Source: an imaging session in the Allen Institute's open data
# Strong gratings quiet most interneurons in one patch of visual cortex, but the effect waxes and wanes

Inhibition in the cortex is usually expected to grow with the stimulus, keeping pace with excitation. In the upper layers of this mouse's primary visual cortex, most inhibitory neurons did the reverse. As a drifting grating gained contrast, five in six became less active and only one in eleven became more active. The quieted cells lay at every depth, from layer 1 down to 300 µm, and after slow gratings they took seconds to recover.

The suppression was not a fixed property of these cells. It was missing during the first minute of gratings and strong for the next twenty. It then faded for several minutes as the mouse grew quiet, and returned in weaker form for the second half of the hour.

## The circuit and the experiment

Cortical interneurons fall into a few families. Parvalbumin (PV) cells inhibit the cell bodies of excitatory neurons, and somatostatin (SST) cells inhibit their dendrites. Cells containing vasoactive intestinal peptide (VIP) mainly inhibit SST cells, which inhibit them in return. Layer 1 has its own interneurons, including the slow-acting neurogliaform cells. Because interneurons inhibit one another, a stimulus that excites one family can silence others.

Earlier work in visual cortex found that high-contrast gratings excite SST cells and push many VIP cells below baseline. Such suppression was rare in the SST and excitatory cells tested (Millman et al., 2020, eLife). In auditory cortex, SST cells also tightly control the sensory responses of layer 1 interneurons (Abs et al., 2018, Neuron).

Here the calcium indicator jGCaMP8s was targeted to all inhibitory families in a six-month-old female mouse. Eight planes, each 400 µm across and lying 32 to 302 µm deep, were imaged about nine times a second. They held 459 interneurons with clear signals, counting cells seen in two planes only once. The recording does not identify any cell's family, so every such assignment below is a guess.

The mouse had no task and was free to walk on a disc. She saw 1,093 gratings drifting in eight directions, each lasting two seconds and followed by one second of grey. One 14-minute block varied contrast from 5% to 80% at a slow drift of 1 cycle per second. The next held contrast at 80% and varied drift rate from 1 to 15 cycles per second. After six minutes of grey, both blocks were repeated. The logged grating times ran 20 seconds early and were realigned, and the identity of each grating was inferred from its numbering and the cells' tuning.

Activity is expressed as a percentage of each cell's baseline fluorescence (ΔF/F), and changes are given in percentage points. A response is the change from just before a grating to its final second.

## Contrast suppresses a majority and drives a minority

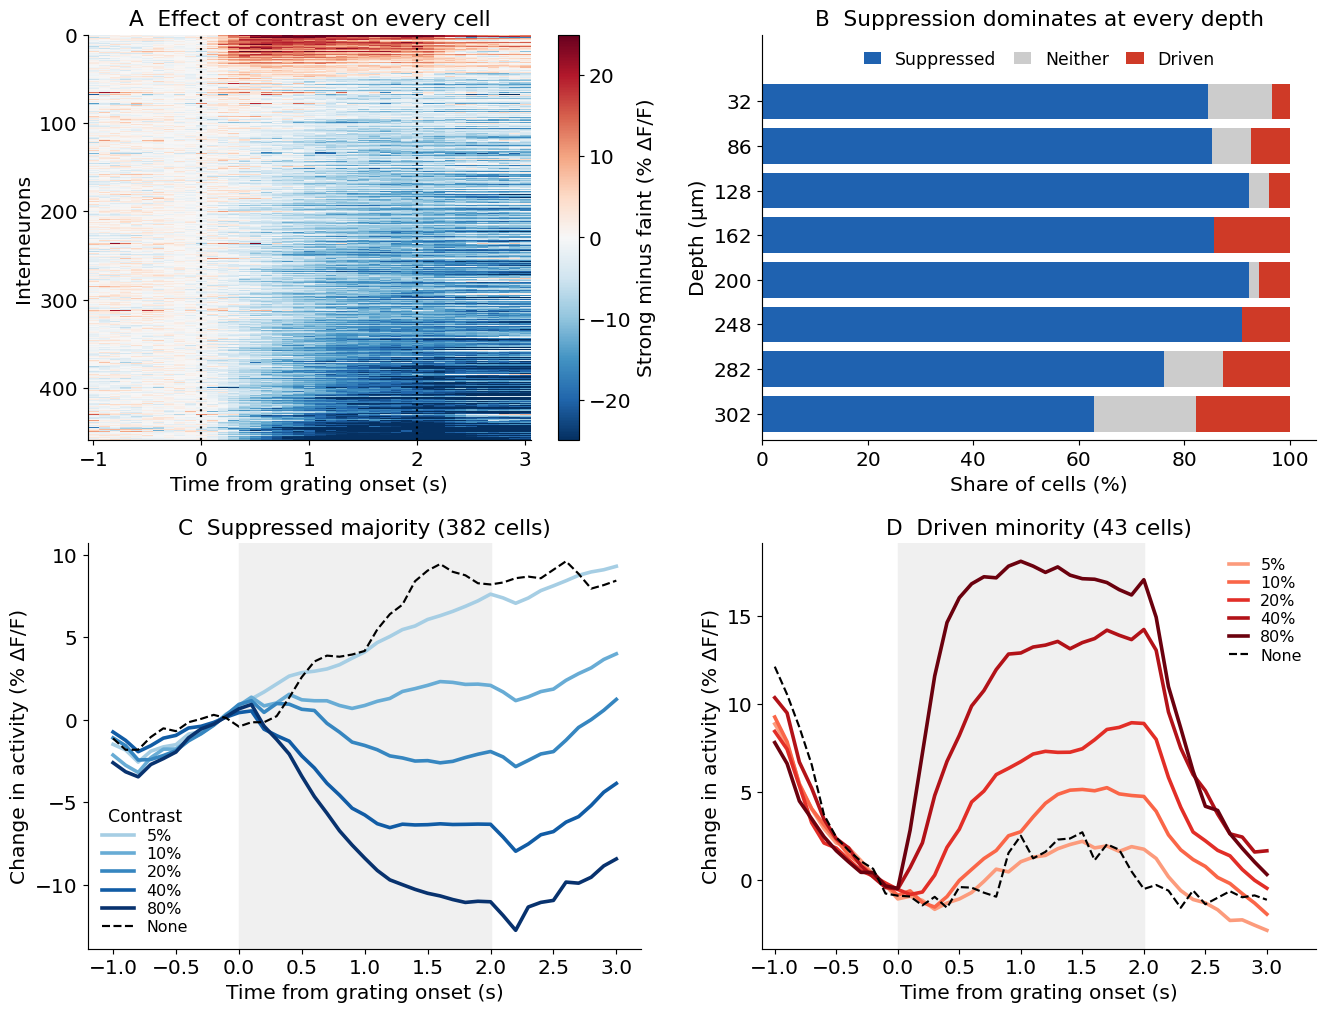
Of the 459 interneurons, 382 (83%) responded less as contrast rose, and 43 (9%) responded more. I call these the majority and the minority. Each doubling of contrast lowered the majority by about 4 points, with no sign of levelling off. Between 5% and 80% contrast the majority lost 16 points and the minority gained 16. The majority's rate of calcium events, a rough stand-in for firing, fell to a third. At 80% contrast, 338 cells dropped reliably below their own level just before the grating.

Suppressed cells made up 84% of the shallowest plane, in layer 1, and 76–92% of each plane down to 282 µm. Their share fell to 63% at 302 µm. Driven cells were twice as common in the two deepest planes as above them, 15% against 7%. The division was stable: 90% of the cells suppressed in the first contrast block leaned the same way half an hour later, as did all 38 cells driven in that block.

So widespread a dimming could be an artefact, because gratings increase blood volume and can dim even an inert fluorescent protein (Yogesh et al., 2025, eLife). Indeed, the surrounding mesh of inhibitory axons and dendrites dimmed almost as much as the suppressed cell bodies, by 18% against 20% of their light above the detector's dark level. Blood may contribute, but it is an unlikely main cause. Average blood-related signals in that study were of the order of 1%, and here the driven cells brightened in the same planes. The fall was also detectable within about 0.2 seconds, which is early for a change in blood flow. Nor was it simply stray light from the mesh, since 363 cells remained suppressed with that background subtracted in full. Running did not explain it either. Speed did not vary with contrast, and 237 cells were reliably suppressed in the third of trials when the mouse stood still.

The minority behaves as SST cells are known to, and the majority as VIP cells do. Yet VIP cells are far too few to make up 83% of interneurons. The majority probably spans several families, including layer 1 cells and perhaps PV cells, although gratings usually excite those. One plausible mechanism is that SST cells inhibit these other interneurons directly while also quieting the excitatory neurons that feed them. Visual cortex is known to operate in a regime where extra drive to inhibitory cells can lower inhibitory firing overall (Sanzeni et al., 2020, eLife).

## The suppression is missing at first, and later lapses again

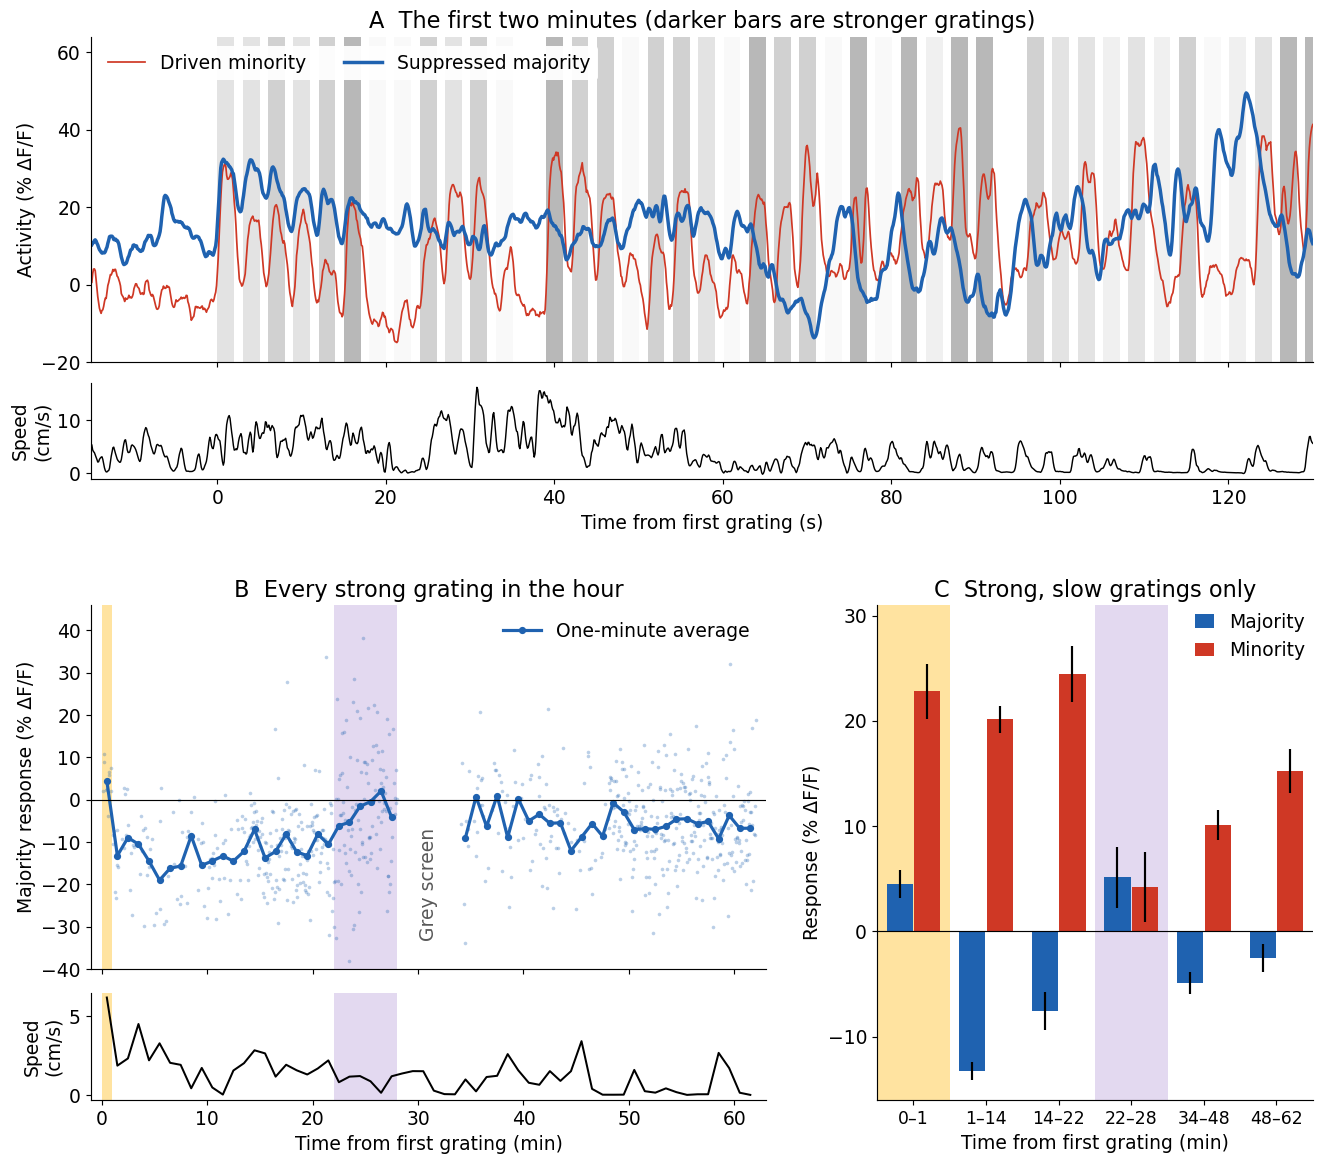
The first grating of the session raised the majority by 19 points. Ten strong gratings, of 40% or 80% contrast, appeared in the first minute, and nine of them raised the majority, for an average over all ten of +4 points. Of the 100 strong gratings in the rest of that block, 93 lowered it, and the average was −13 points.

Of the majority's cells, 69% had a positive response in the first minute, against fewer than 1% in the rest of the block. The early excitation was clearest between 128 and 248 µm, and only there did it clearly exceed the brightening of the surrounding mesh. In the two shallowest planes the cells were neither excited nor suppressed on average.

The minority did not change. It responded with 22 points in the first minute and 20 points in the rest of the block. The grating was therefore reaching the cortex and driving these cells at full strength from the start, while the majority escaped suppression.

The mouse ran most persistently during that minute, and the reversal came as she slowed. Speed alone does not account for it, however. Seven later strong gratings met her at nearly the same speed (6.3 against 6.9 cm/s), and all seven suppressed the majority. So did 29 of 30 shown during later spells of sustained walking. Six minutes of grey did not restore the early excitation either: in the minute after that pause, strong gratings lowered the majority by 9 points.

My guess is that the sudden arrival of gratings, or the alertness it caused, gave the majority extra excitation or weakened the inhibition reaching it. Whether the mouse had seen such gratings before is unknown. A related shift is known over days, as PV cells disengage from a familiar grating and SST cells respond more (Hayden et al., 2021, Journal of Neuroscience). Here the change took about a minute and needed no growth in the driven cells' response.

The suppression lapsed again between minutes 22 and 28, as the mouse slowed from 2.0 to 0.8 cm/s (panel B). Gratings then lowered the majority by only 3 points, against 11 in the preceding eight minutes, and its mean activity climbed from 6% to 32%, about its level on a grey screen. This time the minority failed too: its response to the slowest gratings fell from 24 points to 4 (panel C). Drowsiness or partly closed eyes could weaken both responses together. The majority's response also hovered near zero in several later minutes. I noticed these episodes without having predicted them, so they need confirming in other mice.

## The suppression outlasts a slow grating

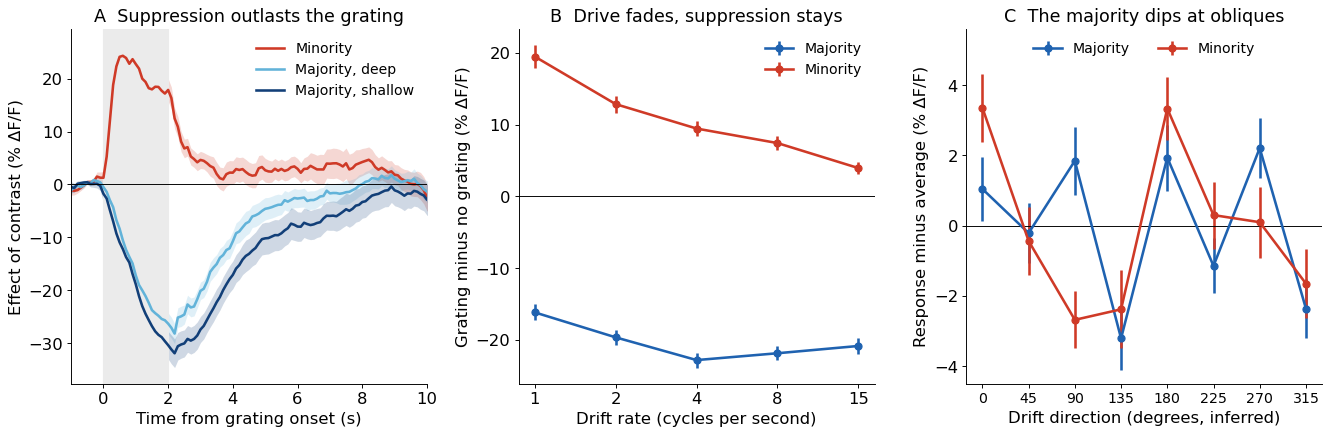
The two groups' signals follow different timescales. The minority reached half its contrast response in about 0.2 seconds, and the majority in about 0.7 seconds, partly because a fall in firing shows only as calcium clears. In the first block, where the effect was largest, the minority's signal halved within 0.4 seconds of the grating's end (panel A). The majority needed 2.1 seconds to recover halfway, with a 95% interval of 1.7 to 2.7 seconds. Cells at 200 µm and above recovered more slowly than deeper ones, 2.3 against 1.8 seconds. Recovery was quicker after fast gratings. In the drift-rate blocks, the majority regained 8 points in the second after gratings of 4 to 15 cycles per second, but only 1 point after the slowest.

Each grating arrived while the majority still carried the mark of the last. This changes the meaning of its apparent liking for faint gratings. The majority rose by 6 points during a 5% grating, but it rose by 8 points on the 14 occasions in the contrast blocks when no grating appeared. The rise during a 5% grating was 10 points after a strong predecessor and under 4 after a faint one. Much of what looks like a response to low contrast is recovery from high contrast. I did not detect the preference for one direction of faint motion that Millman and colleagues found in VIP cells.

Slow inhibition through GABA-B receptors, or a slow return of excitation, could produce this memory. Calcium also lags behind firing, and by different amounts in different cell types, so these times are upper limits on the electrical ones.

## The majority is not a mirror image of the minority

If the driven cells simply inhibited the rest, the stimuli that drive them best should suppress the rest most. That held for contrast but failed for drift rate (panel B). Measured against the 13 trials with no grating, the minority's response shrank from about 20 points at 1 cycle per second to 9 points at 4 cycles and 4 points at 15 cycles. The majority's suppression meanwhile went from 16 points to 23 and then 21. In 92% of its cells, suppression was deeper at 4 cycles per second than at 1.

Orientation gave a second mismatch (panel C). Oblique gratings left the majority 3.5 points lower than horizontal and vertical ones did. This bias was reliable in 264 of its cells and reversed in only four, and it had the same sign at every contrast and drift rate. Obliques did not drive the minority harder; on average they drove it 2 points less. Nor did the two groups reliably oppose each other across gratings of equal contrast and drift rate. Their correlation ranged from −0.22 to +0.27 across the four blocks.

The minority's average activity thus cannot be the whole cause of the suppression. Part of it may come from deeper inhibitory cells. Gratings of 4 to 15 cycles per second still excited 13 of the 19 driven cells in the two deepest planes, but only 4 of the 24 above them. Part may be a loss of excitation, from the thalamus or from local excitatory cells. The shared orientation bias could likewise be inherited from that input.

## Both groups stir before the mouse steps

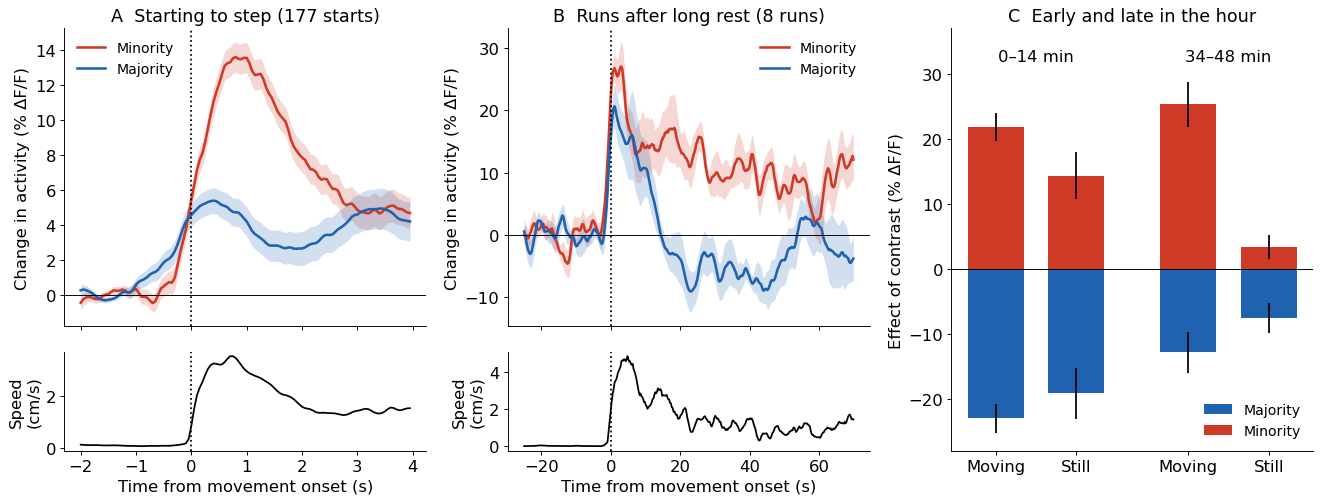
Movement pushed the two groups in the same direction. The mouse was moving for 28% of the session, mostly in short spells of a few centimetres per second. Across 177 starts, 306 interneurons (67%) became more active, beyond what the gratings predicted. They included 42 of the 43 minority cells and 236 of the 382 majority cells. Excitation was more common in the three deepest planes than above them, 81% against 58%. Only 21 cells became less active, and their fall was apparent only relative to the brightening tissue around them.

Both groups began to rise about 0.2 to 0.5 seconds before the disc turned, and neither reliably started first (panel A). The majority finished sooner. By the start of movement it had completed 85% of its 5-point rise. The minority kept climbing and peaked at 14 points 0.8 seconds after the start, close to the peak of speed. The cell-by-cell pattern was similar for the 14 starts on a plain grey screen (correlation 0.75), so it did not require a grating.

Locomotion is known to excite VIP, SST and PV cells during visual stimulation (Pakan et al., 2016, eLife). The early rise here suggests that both groups receive a signal of arousal or preparation, perhaps acetylcholine or input from other cortical areas, and that the minority also follows the movement itself. A shift of posture too small to turn the disc could also precede each start.

## After a run, the minority stays raised

Eight times, the mouse broke at least 25 seconds of rest with a sustained run (panel B). In the first five seconds both groups surged, the majority by 18 points and the minority by 25. Even then, gratings kept their suppressive effect: all 17 strong gratings early in these runs lowered the majority.

Then the groups parted. Between 20 and 50 seconds after the start, the minority remained 11 points above its resting level, and it was raised after all eight runs. The mouse had slowed to about 1 cm/s but was still stepping a third of the time, which explains part of this. The minority stood about 16 points above rest during those steps and 7 in the pauses between them.

The majority's surge was over by then. It lay 6 points below rest after these eight runs, but that dip is not dependable. Across all 15 runs that followed at least 15 seconds of rest it vanished, while the minority stayed 7 points up.

A plausible reading is that rousing briefly excites both groups, and that a longer restless state then favours the driven cells. With no measure of pupil size here, this remains a guess.

## Later in the hour, the minority responds weakly unless the mouse moves

The mouse grew quieter, moving for 43% of the first block and 12% of the last. Between the two contrast blocks, the majority's fitted effect of contrast shrank from 23 points to 9, and the minority's from 19 to 12. These two declines had different characters (panel C).

The minority lost nothing as long as the mouse was moving. Its contrast effect was 22 points early and 25 points late. When she was still, the effect collapsed from 14 points to 3. The collapse was not permanent: in the final block, strong slow gratings raised the minority by about 10 points during stillness, against 26 during movement. The cells had not tired; their response depended on her state. Perhaps early stillness was an alert pause and late stillness was drowsier, possibly with the eyes partly closed. Locomotion is known to increase SST responses to large stimuli (Dipoppa et al., 2018, Neuron), which fits the proposed identity of these cells.

The majority's suppression weakened in both states, from 23 to 13 points during movement and from 19 to 8 during stillness. This could be adaptation, but two observations argue for caution. First, the focal planes drifted by 11 to 12 µm over the hour. Cells that grew brighter kept 55% of their suppression and cells that grew dimmer kept 30%, so drift probably exaggerates the loss, although it is unlikely to explain all of it. Second, the decline was not steady. During movement, gratings lowered the majority by the same 8 points in both drift-rate blocks, the second of which ended the session.

## What this patch of cortex suggests

In this one mouse, strong slow gratings shifted inhibitory activity from a broad, continuously active population to a small, fast one. The broad population held a memory of recent contrast for a few seconds. The small one tracked the present stimulus and, later in the hour, did so best when the animal was active.

Fewer active interneurons need not mean less inhibition of excitatory cells, which were not recorded. If the guessed identities are right, inhibition moves toward the dendritic synapses made by SST cells when a strong, slow pattern fills the view. That shift is not automatic. The broad population was spared when the gratings first appeared, and both populations lost much of their response during a quiet spell.

